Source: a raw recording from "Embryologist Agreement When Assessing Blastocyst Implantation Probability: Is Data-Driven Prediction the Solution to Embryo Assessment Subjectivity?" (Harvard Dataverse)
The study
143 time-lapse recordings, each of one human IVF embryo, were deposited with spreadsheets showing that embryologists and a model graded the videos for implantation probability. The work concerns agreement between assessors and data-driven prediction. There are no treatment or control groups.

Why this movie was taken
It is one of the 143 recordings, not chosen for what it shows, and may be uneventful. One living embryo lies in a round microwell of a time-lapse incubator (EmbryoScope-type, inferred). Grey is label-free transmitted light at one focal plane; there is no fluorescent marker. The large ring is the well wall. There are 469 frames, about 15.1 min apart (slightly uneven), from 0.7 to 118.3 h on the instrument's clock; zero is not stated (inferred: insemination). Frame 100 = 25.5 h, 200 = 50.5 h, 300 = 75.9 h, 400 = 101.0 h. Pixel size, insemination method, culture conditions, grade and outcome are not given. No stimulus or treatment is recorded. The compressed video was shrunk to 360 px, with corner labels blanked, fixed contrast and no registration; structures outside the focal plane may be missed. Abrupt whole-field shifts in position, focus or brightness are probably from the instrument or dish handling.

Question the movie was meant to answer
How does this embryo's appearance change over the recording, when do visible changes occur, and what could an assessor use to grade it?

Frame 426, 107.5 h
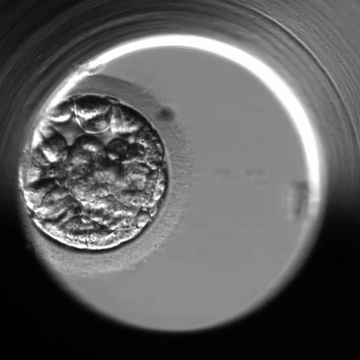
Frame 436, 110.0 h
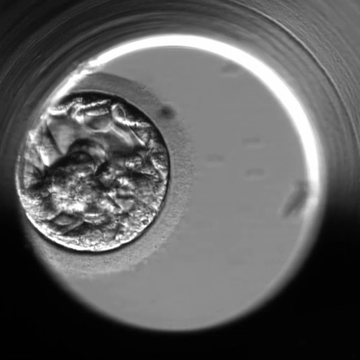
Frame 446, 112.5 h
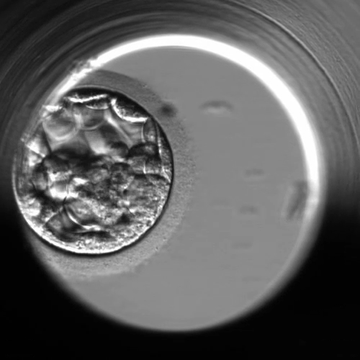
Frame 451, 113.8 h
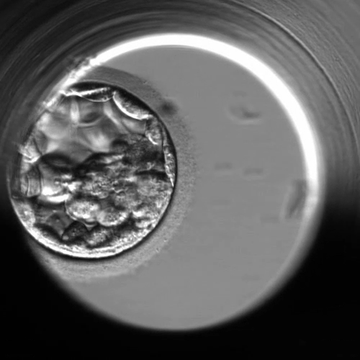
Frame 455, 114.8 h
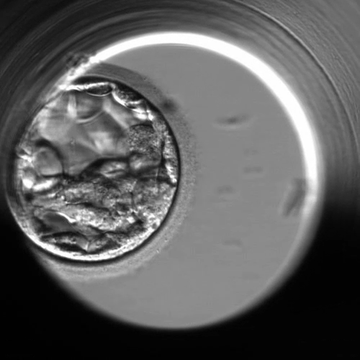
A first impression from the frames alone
Three shrinkages about 3 h apart, the last one larger. My notes record small losses of width at 108.8-109.0 h (1-2%), 111.8-112.0 h (1-2%) and 114.8-115.3 h (about 5%). Their onsets fall near frames 431, 443 and 455, about 12 frames apart each time. Fluid-filled blastocysts are known to leak or contract and refill. Regular spacing with a larger third event could reflect pressure building to a junction-leak threshold, or pulses of outer-layer contractility. Three events cannot establish a rhythm, the first two are close to measurement error, and no fourth shrinkage was noted near 117.8 h. An instrument or refocusing cycle of 12 frames would also have to be excluded.

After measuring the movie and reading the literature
Blastocyst shrinks three times; no proven rhythm
While filling with fluid, this one human embryo shrank briefly three times, the third time more strongly, which is commonly reported behaviour, and the roughly three-hour spacing could easily be chance.

Against the rhythm first: it rests on 2 intervals in 1 embryo, chance gives intervals this similar 18% of the time, no fourth event was recorded, and 0 of 3 other embryos kept such a rhythm.

A blastocyst swells as its outer cells pump fluid into a cavity. When that layer leaks or contracts, the embryo shrinks and refills. The first reader saw three shrinkages about 3 h apart, the last one larger.

All three shrinkages are real. A circle fitted to the outline shows radius falling 1.7% after frame 431, 1.3% after 442 and 4.4% over 455-457. Noise is about 0.16 px, and known rescalings are recovered. Searched blindly from frame 421, only 432, 443, 456 and 457 exceed three noise standard deviations; a smaller fall at 441 does not. The outline moves inward in all seven sectors at these frames. If the embryo is spherical, about 5%, 4% and 13% of volume was lost (inference).

The instrument is an unlikely cause. Well rim and outer ridges shift by at most 0.28 px, and their sharpness does not step. Some measurements are less clean: background brightness rises by 1.5% at frame 456, sharpness near the zona falls there, and inward movement at 432 is unequal between sectors, so part of it may be a change of shape. The images are one compressed focal plane; depth was not seen. Compression or downsizing would not move the outline while leaving the well in place (inference).

Onsets are 11 and 13 frames apart, or 9 and 15 if the doubtful earlier dip starts the second event. Growth continues from 460 to 469 without a fourth, but recording stops about when one would be due. The larger third loss fits a fuller cavity, but one instance cannot test a pressure threshold.

All three other embryos opened also shrank abruptly, at irregular times. One showed a single 12-frame interval, followed by an 18-frame interval and then much shorter ones.

The best explanation is ordinary weak contraction during expansion. The shrinkage is seen; junction leak, active contraction and cell division as triggers are untested. The nearest paper opened, PMC11247853, reports up to six collapses per human blastocyst and discusses oscillating expansion. Others separate weak contractions from collapse and blame weak tight junctions. I found no published test of regular intervals for such small events, but some papers were closed, as was the source paper; the deposit record does not mention them. What is new is only three small measurements in one embryo. The finding is real but ordinary.

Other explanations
1. Instrument, focus or magnification cycle: about 2%. Rim shift at most 0.28 px while edges moved up to 4 px; other movies dip at other frames. The 1.5% background change at 456 is unexplained; a larger embryo may dim the field (inference).
2. Segmentation noise for the two small events: about 3%. Both exceed 3 sd and two methods agree.
3. True ~3 h oscillator or regular pressure-threshold cycle: about 5%. Similar intervals and the larger third event fit; chance at 18%, no fourth dip and 0 of 3 other movies count against.
4. Leak at trophectoderm division: untested in one focal plane; a possible trigger within the best explanation, as is active contraction.
5. Rotation or shape change without volume loss: unlikely for 456-457 (7 of 7 sectors inward). The 432 movement is unequal, so part of it could be shape change; depth was not imaged.

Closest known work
Nearest: PMC11247853 (opened). Human time-lapse collapses, 1-6 per blastocyst, automated area tracking; first collapse before full blastocyst at 106.6 h, ~24% shrinkage, recovery ~1 h; discusses oscillating expansion. Same: repeated shrinkage at this age. Differs: larger events; no interval regularity in the passages read. What is left as new here: only frame-by-frame values for three small events in one embryo.
PMC6993169 (opened in part): below 50% volume loss is a contraction; cites repeated contraction in rabbit (1929) and weak contractions in mouse.
PMC6993166 (opened in part): percent contraction in human blastocysts, largest event only; weak tight junctions.
PMC6334947 (opened in part): counts contractions in thawed human blastocysts.
PMC8933899 (opened in part): human expansion curves; leaves collapses for future work.
PMC10546075 (not opened): meta-analysis of collapse. PMC4848576 (mouse contraction frequency) could not be opened.

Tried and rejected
Free path tracing jumped to the outer zona edge and circle fits from a wrong centre drifted; both discarded. Circle fits on the other movies partly missed the outline, so kymographs and ray displacement were used. Well-rim radius too noisy, replaced by patch registration. The earlier background patch overlapped the zona region and was replaced by clear patches. My earlier statements that 441 made the second event clearly double and that background did not step are withdrawn. The 414-420 fall was set aside as a cycle because it was slow and preceded zona filling.

